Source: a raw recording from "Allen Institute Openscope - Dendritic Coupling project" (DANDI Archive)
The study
Awake head-fixed mice, free to run on a wheel, view Gabor-patch sequences and natural movies whose patterns are violated in later sessions. Two depths of a visual cortical area are imaged together to study dendrite-soma coupling and prediction.

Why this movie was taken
It is one recording of many, not chosen for what it shows. Male mouse 635489 (Cux2-CreERT2;Camk2a-tTA;Ai93, 147 days old), posteromedial visual area (PM). Layer 2/3 pyramidal neurons express GCaMP6f (brighter when calcium rises with activity). Left panel: nominal depth 40 µm, aimed at apical dendrites, may include upper somata. Right: 176 µm, aimed at cell bodies. Bright cells can ghost at the same spot in the other panel. Blank screen 0 to 9.9 s; then regular Gabor sequences to 50.2 s (four 0.3 s images, 0.3 s blank, repeating every 1.5 s), no violations. Recorded running speed is 0 throughout. Two-photon, 9.5 Hz, three raw frames averaged per movie frame (about 0.3 s), so single images are barely separable in time. Motion-corrected and denoised by the authors; contrast fixed but set separately per panel, gamma 0.7. Panels trimmed and shrunk; possibly rotated or mirrored. Scale not recorded.

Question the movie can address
Does calcium activity in each plane change over time, including between blank screen and Gabor sequences, and do the two planes change together?

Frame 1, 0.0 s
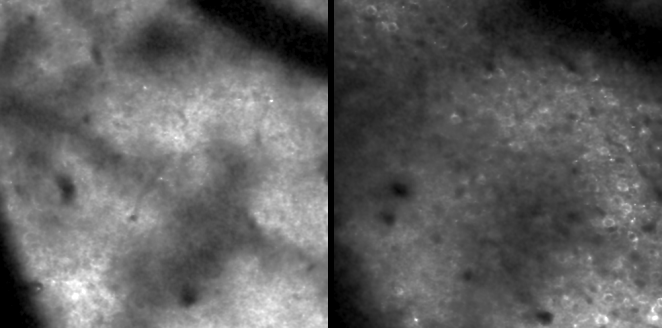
The layer 2/3 pyramidal neurons of area PM are sampled here at two levels: their apical tufts, which branch through layer 1, and their cell bodies below. From other work, feedforward visual input arrives largely on basal and proximal dendrites, while layer 1 carries much of the feedback from higher areas. Backpropagating spikes and dendritic calcium events can link the two compartments, and this coupling may let the cortex compare prediction with input. The regular Gabor sequences will test whether activity in either plane changes with stimulation.

For now the mouse is stationary before a blank screen, so any activity is spontaneous or state-driven. In the shallow plane GCaMP6f fills a dense mesh of fine processes, probably mostly tufts with some axons, with few resolvable branches; the close-up shows this grain without clear cell bodies. In the deep plane many somata appear as rings, because GCaMP6f stays largely out of the nucleus, a sign of healthy expression. Surface vessels probably cast the broad dark bands, and the compact dark spots are probably vessels passing through the tissue, so dimness there does not mean silent neurons. Brightness in one frame mixes expression with calcium, so the brightest cells cannot yet be called active.

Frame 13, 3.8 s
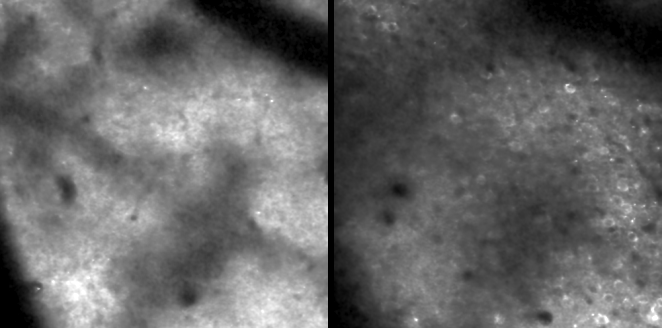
Individual layer 2/3 neurons fire spontaneously, one here and one there, and by the end a weak field-wide rise has begun around them. In the deep plane one soma, among the bright cells far from the large surface vessel, flares strongly by 1.3 s, is already much dimmer at 1.9 s and is a faint ring again by 2.5 s. That fast rise and decay over about a second fits a short burst of action potentials: calcium enters through voltage-gated channels and is then pumped out and buffered. Another soma flares near 2.2 s, and a third, close to the vessel, at 3.5 to 3.8 s. These cells can now be called active; most bright rings still cannot.

In the tuft plane a soft patch brightens at the first soma's position and time; a ghost explains it at least as well as that cell's own dendrite. Small points light up between 2.2 and 3.2 s without a deep match, probably local dendritic or axonal calcium. From about 3 s the tuft mesh and the diffuse deep signal brighten together, by roughly 8% at 3.8 s. Many weak signals in dendrites and axons probably add up here, so the two planes can rise together without any identifiable cell linking them.

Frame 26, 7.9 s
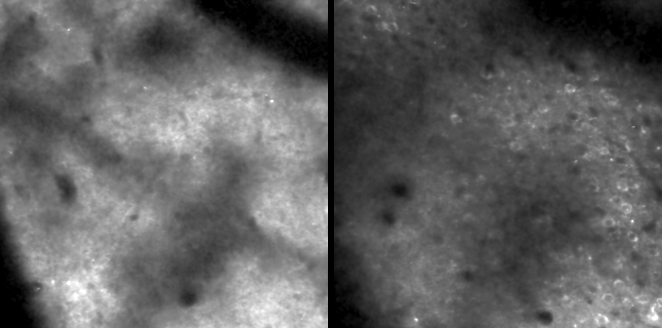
A field-wide rise in layer 2/3 calcium peaks at 4.1 s in both planes and dies away by about 5.5 s, while the active somata return to rest. The tuft mesh and the diffuse deep signal climb and fall together, to roughly 7 to 8% above their usual level, and the dark vessels hardly change. This probably sums weak activity across many dendrites and axons, perhaps during a brief change in brain state, since the screen is blank and the mouse is still; blood-volume changes could add to it.

The soma near the large vessel that was bright at 3.8 s has dropped sharply by 4.4 s, though it rises slightly once more near 7.6 s. A soma at the edge of the field, near the dark through-vessel, peaks at 4.1 s and fades. Both fit brief spike bursts followed by calcium clearance. Most other rings hold steady, so their brightness could still reflect expression or slow tonic calcium. Small tuft points come and go singly, and one-frame points remain uncertain. The planes are therefore linked in their diffuse signal, but no tuft branch can be tied to a flaring soma.

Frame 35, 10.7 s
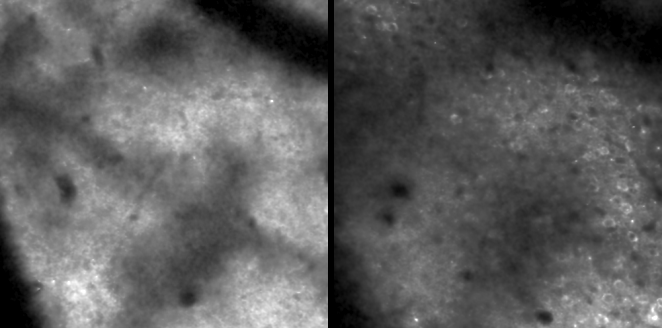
Layer 2/3 tissue dims slightly in both planes just after the first Gabor images appear at 9.9 s. The tuft mesh and the diffuse deep signal are steady or rising until 9.8 s, then fall by roughly 8% by 10.7 s, almost evenly across the field and at the same time. Suppression of ongoing activity by the new stimulus could do this. Blood-volume changes are another candidate: in other work, gratings lowered the apparent brightness of activity-insensitive GFP in visual cortex (PMC12119086). One onset cannot show that the Gabors caused it.

No group of somata brightens by 10.7 s, about 0.8 s into the sequence. GCaMP6f would normally report a strong burst within that time, so a large synchronous excitatory onset response is unlikely. Sparse responses remain possible: in other work, layer 2/3 cells respond selectively to orientation and position, and a few spikes may raise calcium too little to stand out here. One soma below the large vessel, a conspicuous ring at 7.9 s, is much fainter by 10.7 s, probably from calcium clearing after earlier firing plus the shared dimming.

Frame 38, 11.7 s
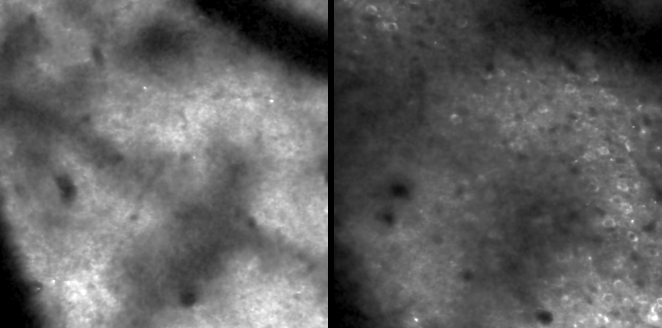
The diffuse layer 2/3 signal recovers in both planes as the first Gabor sequence ends (about 11.1 s), the 0.3 s blank passes and the second sequence begins (about 11.4 s). The tuft mesh and the deep neuropil regain most of the lost brightness between 10.7 and 11.4 s, rising together. Recovery starts while Gabors are still on the screen, so the dimming was a transient and not a level held by the stimulus. A brief suppression or a short vascular change would both behave this way.

No group of somata brightens at any of these steps. The window now covers all four images plus time for GCaMP6f to rise, so the lack of a strong shared somatic response extends to the whole first sequence. The second has barely started and cannot yet be judged. The tuft mesh keeps its pattern, and its persistent bright points show no surge of their own. Feedback may still reach these dendrites, since subthreshold input can leave calcium almost unchanged. The planes move together in this interval, but only in a signal summed over many processes, which says little about single-cell coupling.

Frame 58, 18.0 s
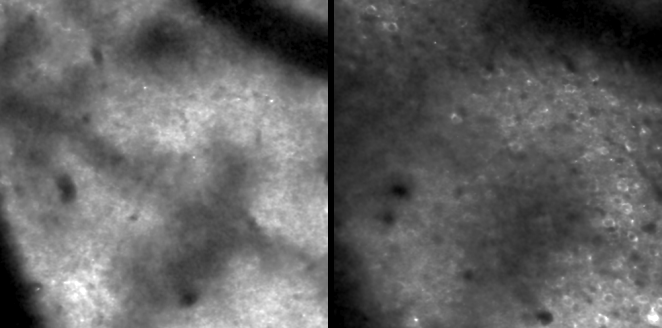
Layer 2/3 activity remains sparse as the Gabor pattern repeats: five full sequences have now passed and the sixth is under way, yet no group of somata fires together. The strongest event belongs to one soma beside a small dark vessel profile, away from the bright clusters. It flares at 13.3 to 13.6 s and is nearly back to rest by 13.9 s, fitting a short spike burst. Another soma, near the large vessel, is bright at 12.9 to 13.3 s. Both fall in the third sequence, but neither shows a comparable flare in the sequences on either side, so a visual response is not shown.

The tuft mesh and the diffuse deep signal rise together around 13.3 s, by only about 5%, then stay nearly level. Many processes may share weak drive while these two cells fire.

One soma in the dense cluster at the field's edge, farthest from the large surface vessel, is brighter and more filled by 18.0 s, probably from a calcium rise after spiking. The tuft plane has no clear counterpart to any of these somata, and their own branches cannot be identified, so single-cell coupling remains untested.

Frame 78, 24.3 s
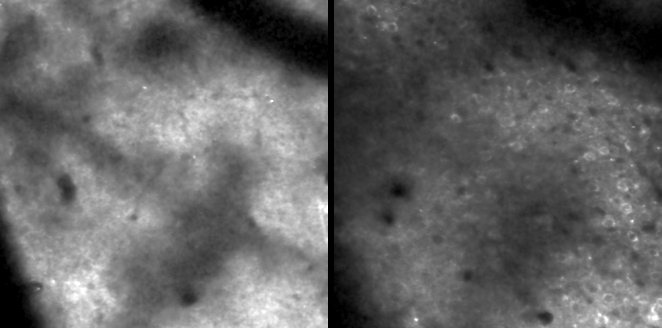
Individual layer 2/3 neurons fire in short, scattered bursts while the population stays sparse; nine Gabor sequences have now finished and the tenth is under way. One soma above the lower dense cluster flares at 20.2 s and is gone by 21.1 s, and a near neighbour flares at 22.4 to 22.7 s. At 23.0 to 23.3 s two others farther up light up together and have mostly dimmed by 24.3 s. One of these, close to the large vessel, is the soma that fired at 3.8 s, so the same cell can fire in blank and Gabor periods. The pair may share input, but one coincidence cannot separate this from chance or tie it to the Gabors.

A bright point in the tuft plane at 20.2 s matches the flaring soma's position and timing at about 7% of its strength, so it is probably a ghost rather than dendritic coupling.

More convincing is a thin process at the tuft plane's edge, visible from about 20 s. One segment peaks at 23.0 s and another at 24.3 s, while the mesh beside it keeps its pattern and the deep plane shows nothing there. It probably reports calcium in parts of one dendrite or axon. Its first peak coincides with the paired flares, but its parent cell is unknown.

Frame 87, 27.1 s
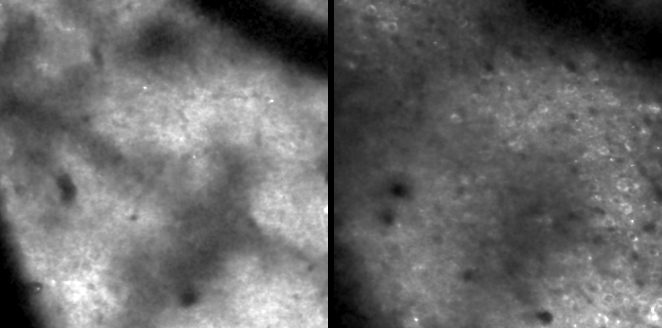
Layer 2/3 activity rises across the field in both planes, and two neurons fire almost together at its start. Both somata lie in the dim zone between the pair of dark through-vessels and the brighter clusters. One is brightest at 26.2 s and already fading at 26.5 s, when the other peaks; both have largely faded by 27.1 s, fitting short spike bursts. Several further somata, near the field's edge and among the bright cells, brighten between 26.5 and 27.1 s.

Around them the diffuse signal climbs from 26.2 s to a peak at 27.1 s, by roughly 13% in the deep plane and 8% in the tuft mesh. Rings and vessels keep their contrast, so activity in many processes explains this better than a change of focus. Strong shared input or a change in brain state could drive it. It starts around the end of the eleventh Gabor sequence and builds into the twelfth, but earlier repeats brought no match, so it is not a shown visual response.

The deep signal rises first in a patch around the two flaring cells, and the tuft mesh brightens most not far above it. The edge process in the tuft plane is fading by now and does not follow this rise.

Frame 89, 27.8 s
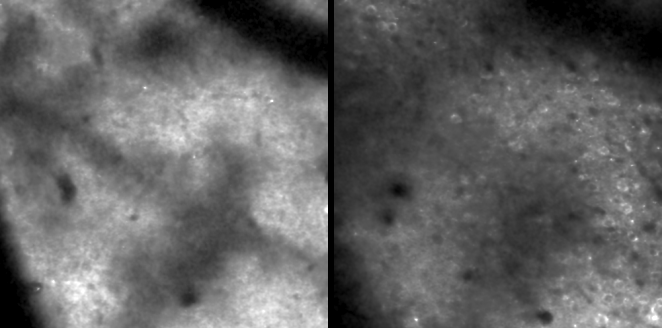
The field-wide layer 2/3 rise dies away in both planes as the twelfth Gabor sequence ends (about 27.6 s) and its blank begins. The tuft mesh and the diffuse deep signal fall together from their 27.1 s peak and are close to their usual level by 27.8 s, losing roughly 7% and 10%. This is about as fast as GCaMP6f lets calcium fall after a burst of activity stops, so the drive to many processes probably ended near 27.1 s. Since the fall starts before the blank, the end of the images did not cause it.

The two cells that flared near 26 s do not fire visibly again. A bright soma at the field's edge, below the large vessel, holds through 27.5 s and is dimmer by 27.8 s, probably calcium clearance on top of the shared decline.

Branches, rings and vessel outlines keep their contrast, so movement is a weak explanation for the joint dimming. It is real evidence that the planes move together, but only as pooled signals; no single dendrite is shown to follow its soma.

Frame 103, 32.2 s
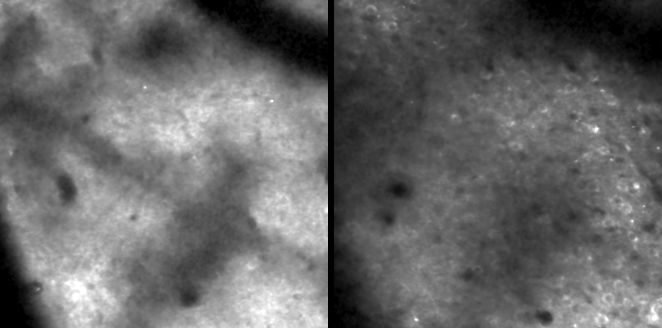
Layer 2/3 neurons fire in turn through the thirteenth to fifteenth Gabor sequences, and then both planes brighten abruptly at 32.2 s. A small, elongated profile, probably a soma with part of a process, flares below the paired through-vessels at 28.4 s and is gone by 29.3 s. At 29.0 to 29.3 s the soma above the lower dense cluster that fired at 20.2 s is active again, as is one of the two cells that fired near 26 s. Another, near the field's edge below the large vessel, peaks at 30.6 s and is weaker by 31.6 s. The fast declines fit spike bursts followed by calcium clearance. Several flares fall near sequence-end blanks, but in different cells, so they show no repeated blank response.

At 32.2 s the tuft mesh and the diffuse deep signal jump together by roughly 9% within one movie frame, while two somata below the large vessel flare. The vessels keep their contrast. So fast and broad a rise suggests synchronous input or firing across many cells, which is more than scattered single-cell activity. It falls in the blank after the fifteenth sequence, but earlier blanks show no such jump.

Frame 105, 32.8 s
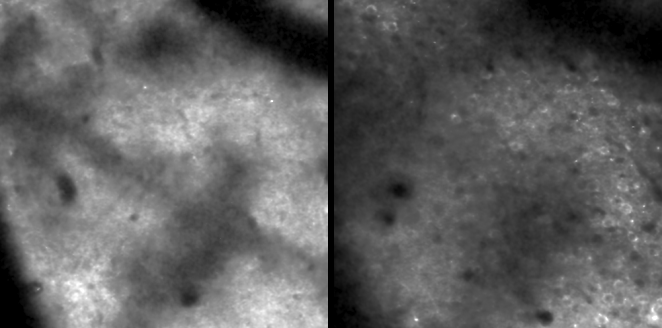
The abrupt layer 2/3 rise ends within about 0.6 s as the sixteenth Gabor sequence begins (about 32.4 s). The tuft mesh and the diffuse deep signal are still raised at 32.5 s and are back at or just below their usual level by 32.8 s, in step. A field-wide event this short fits a brief synchronous volley better than a slow change in brain state or blood volume.

The two somata below the large vessel return to rest with it: both are visible at 32.5 s, but by 32.8 s one is lost among its neighbours and the other is much fainter. Another soma, between the paired through-vessels and the bright cells, is bright only at 32.5 s. These fit calcium clearance after short bursts. No group of somata brightens at the onset of this sequence, although only about 0.4 s has passed, too little to exclude a slower GCaMP6f rise.

In the tuft plane a small curved spot fades by 32.8 s. It matches neither flaring soma's position, so it is not an obvious ghost; it may report local calcium in a dendrite, axon or upper soma. The joint fall is shared by the two planes as a whole and cannot be assigned to one cell's dendrites and soma.

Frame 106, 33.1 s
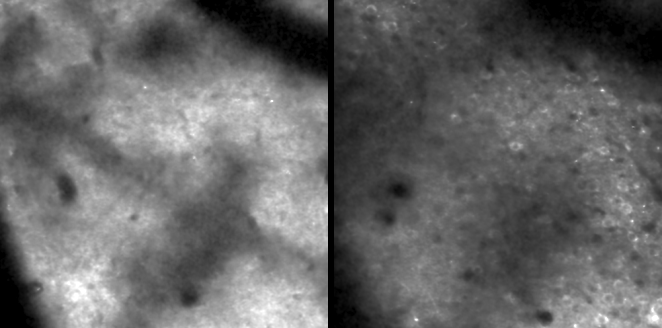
Layer 2/3 activity surges again across both planes, less than a second after the last rise ended. From 32.8 to 33.1 s the tuft mesh and the diffuse deep signal brighten together by roughly 8 to 9%, while vessels and rings keep their contrast. Two such rises close together suggest that a large part of the local network is being recruited in brief volleys.

Within this surge single cells stand out. One soma, on the inner side of the bright cells below the large vessel, was almost lost among its neighbours at 32.8 s and is a clear ring by 33.1 s. Its rise exceeds that of the surrounding tissue, so a spike burst explains it best. A compact profile closer to the vessel also begins to brighten. The surge falls about 0.7 s into the sixteenth sequence, during its third image, whereas the previous one fell in a blank, so neither can be tied to one image.

In the tuft plane a faint new patch, possibly local dendritic or axonal calcium, does not match the flaring soma's position. The planes rise together as a whole, but this gives no link between that soma and a tuft branch.

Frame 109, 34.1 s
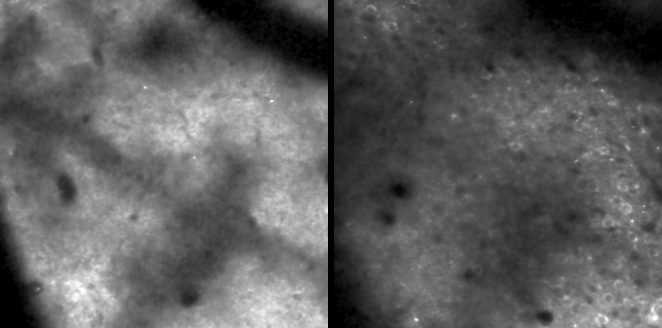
The layer 2/3 surge reaches its peak at 33.4 s, the strongest joint brightening of both planes so far, and is over by 34.1 s. The tuft mesh and the diffuse deep signal stand roughly 10 to 13% above their usual level, then fall below it within about 0.6 s. At the peak at least seven deep profiles, far apart, are bright together: the ring that appeared at 33.1 s, the compact profile nearer the large vessel, one in the dim zone and others toward the field's sides. Most are lost by 33.8 or 34.1 s, fitting spike bursts and calcium clearance. This is therefore a population event riding on a pooled dendritic and axonal signal.

It comes about 1.2 s after the first rise and overlaps the end of the sixteenth Gabor sequence, but earlier repeats show no match, so it is not a shown visual response. Strong shared input is one explanation. A brief epileptiform discharge is another possibility to keep open: such events were seen in one of seven mice of this genotype (PMC5604087), although two rises without electrical recording cannot identify them.

Rings and vessels keep their contrast throughout. The planes are clearly joined in time, but no tuft branch can be assigned to a flaring soma.

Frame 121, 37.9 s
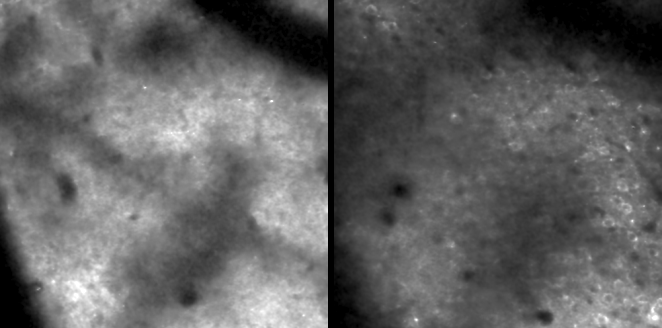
The layer 2/3 signal sinks across both planes to its lowest level so far, then recovers, as the seventeenth and eighteenth Gabor sequences pass. The tuft mesh and the diffuse deep signal drop to roughly 10% below their usual level at 35.3 s and are nearly back by 36.6 s. The dip is deepest in the same part of the field in both planes, beside the paired through-vessels. It follows the 33.4 s surge by about 2 s. Reduced activity after that surge is likely, perhaps through inhibition; a delayed rise in local blood volume, which shades both depths from above, could contribute.

No group of somata brightens in this interval. The clearest new event is a small profile in the dim zone, deeper into the field than the paired through-vessels. It is inconspicuous at 34.1 s and distinct by 37.9 s, probably a soma or process whose calcium has risen after spiking. It appears late in the nineteenth sequence without a clear match in the previous two, so it is not a shown visual response.

In the tuft plane a small bright point appears by 37.9 s that does not match the deep profile's position, so it is not an obvious ghost and its parent is unknown.

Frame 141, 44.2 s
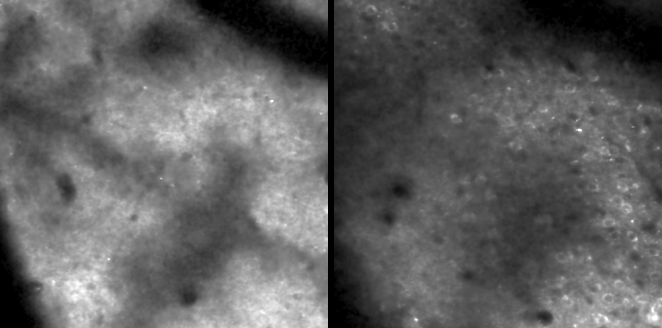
Layer 2/3 activity returns to scattered single-cell bursts, with no strong field-wide event, while Gabor sequences continue to the blank after the twenty-third (about 44.1 s). The small profile that stood out at 37.9 s peaks at 38.2 s and is lost by 38.8 s, fitting a brief spike burst. A soma near the field's edge, among the bright cells, flares at 38.2 to 38.5 s, and another near the lower edge at 39.4 s.

A compact profile in the bright cells below the large vessel fires twice. It is inconspicuous at 42.0 s, peaks at 42.9 s, is still raised at 43.2 s and is back near rest by 43.9 s; by 44.2 s it has risen again. Two separate bursts in a soma or process explain this better than one long calcium event. A few weak rings also appear in the formerly blank dim zone, probably from small calcium rises.

In the tuft plane, two small points appear in the central mesh by 43.2 s and persist, and thin processes stand out toward the edge. Neither point matches the deep profile's position, so an obvious ghost is unlikely; local dendritic or axonal calcium is more likely. They outlast the first deep burst, so they do not simply follow it, and coupling is not shown.

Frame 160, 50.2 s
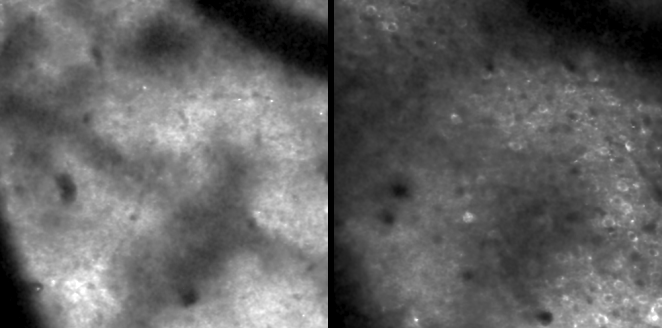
Single layer 2/3 neurons keep firing in turn to the end of this recording. The second burst of the compact deep profile below the large vessel peaks at 44.5 s, is still bright at 45.1 s and is lost by 46.1 s. One of the cells that fired near 26 s flares again at 44.5 to 44.8 s, and the soma near the field's edge that fired at 38.5 s flares more strongly at 49.5 to 49.9 s. So some cells fire repeatedly, each at its own irregular times. By 50.2 s a soma in the dim zone, deeper into the field than the paired through-vessels, flares from at most a faint ring at 49.2 s. It falls in the blank after the twenty-seventh Gabor sequence, but one cell on one repeat shows no visual response.

In the tuft plane, both central points fade between about 45 and 47 s, while a thin process toward the edge becomes clearer, probably from local calcium. The last flaring soma has no clear tuft counterpart. The diffuse signals of the two planes still drift up and down together, but only slightly now. The movie thus ends with pooled co-fluctuation of the planes and no obvious somatic response to the repeating Gabors, and single-cell coupling remains unshown.

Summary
Layer 2/3 pyramidal neurons of PM receive input along their dendrites and fire when enough of it combines. Spikes admit calcium, which GCaMP6f reports before the cell clears it. Two kinds of activity appear. Single somata flare for about a second, such as those at 1.3 s and 3.8 s before the Gabors, 13.5 s, 20.2 s and 50.2 s; some fire again later. Beneath them, the tuft mesh and the diffuse deep signal rise and fall together. They peak at 4.1 s, dip just after Gabor onset (lowest at 10.7 s), climb from 26.2 to 27.1 s, jump briefly at 32.2 s and again at 33.4 s, when at least seven deep profiles are bright, then sink at 35.3 s. These shifts are roughly 7 to 13% of the tissue signal, using an estimated dark level. Rings and vessels keep their contrast through them, so large depth shifts are unlikely, though the denoising could hide small ones.

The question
Largely yes for the planes, no for a clear stimulus effect. Both planes change over time, and their field averages move together (correlation 0.95, no lag). A bright soma's ghost is usually 2 to 9% of its strength, too little to explain this. After the field average is removed, matching places in the two planes still vary together (0.59, against about 0 for different places), so a common gain change is not enough. Pooled calcium in dendrites and axons is the likely main source; in other work, neuropil fluctuations are coherent over at least 200 µm (PMC5519560). Blood volume could contribute. Average brightness differs little between blank screen and Gabors. The dip after onset is no larger than later unprompted ones and did not recur in another recording of this mouse. No change locked to the 1.5 s cycle exceeded chance. Small or selective responses remain possible. This is population coupling: no tuft branch can be assigned to a soma, so dendrite-soma coupling in single cells remains untested.

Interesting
1. Brief field-wide rises at 32.2 and 33.4 s, each under a second and present in both planes, were the fastest population events here. They could be strong shared input. They also call for an epilepsy check, since one of seven Cux2;Camk2a-tTA;Ai93 mice showed epileptiform events (PMC5604087). I am confident the rises occurred, not of their cause. Screening whole sessions by amplitude and width, ideally with field-potential recordings, would decide.

2. The signal fell to its minimum about 2 s after the 33.4 s peak, deepest in the same part of both planes. Inhibition after the surge or a delayed vascular response could explain it. An activity-insensitive fluorophore imaged in the same way would separate them.

3. Some cells recurred: one soma fired at 3.8 and 23.0 s, another at 20.2 and 29.0 s. One of the pair that fired at 26.2 to 26.5 s fired again at 29.3 and 44.8 s without its partner, so that pair is not a fixed ensemble. Full-session traces against time-shuffled events would test which groups recur.

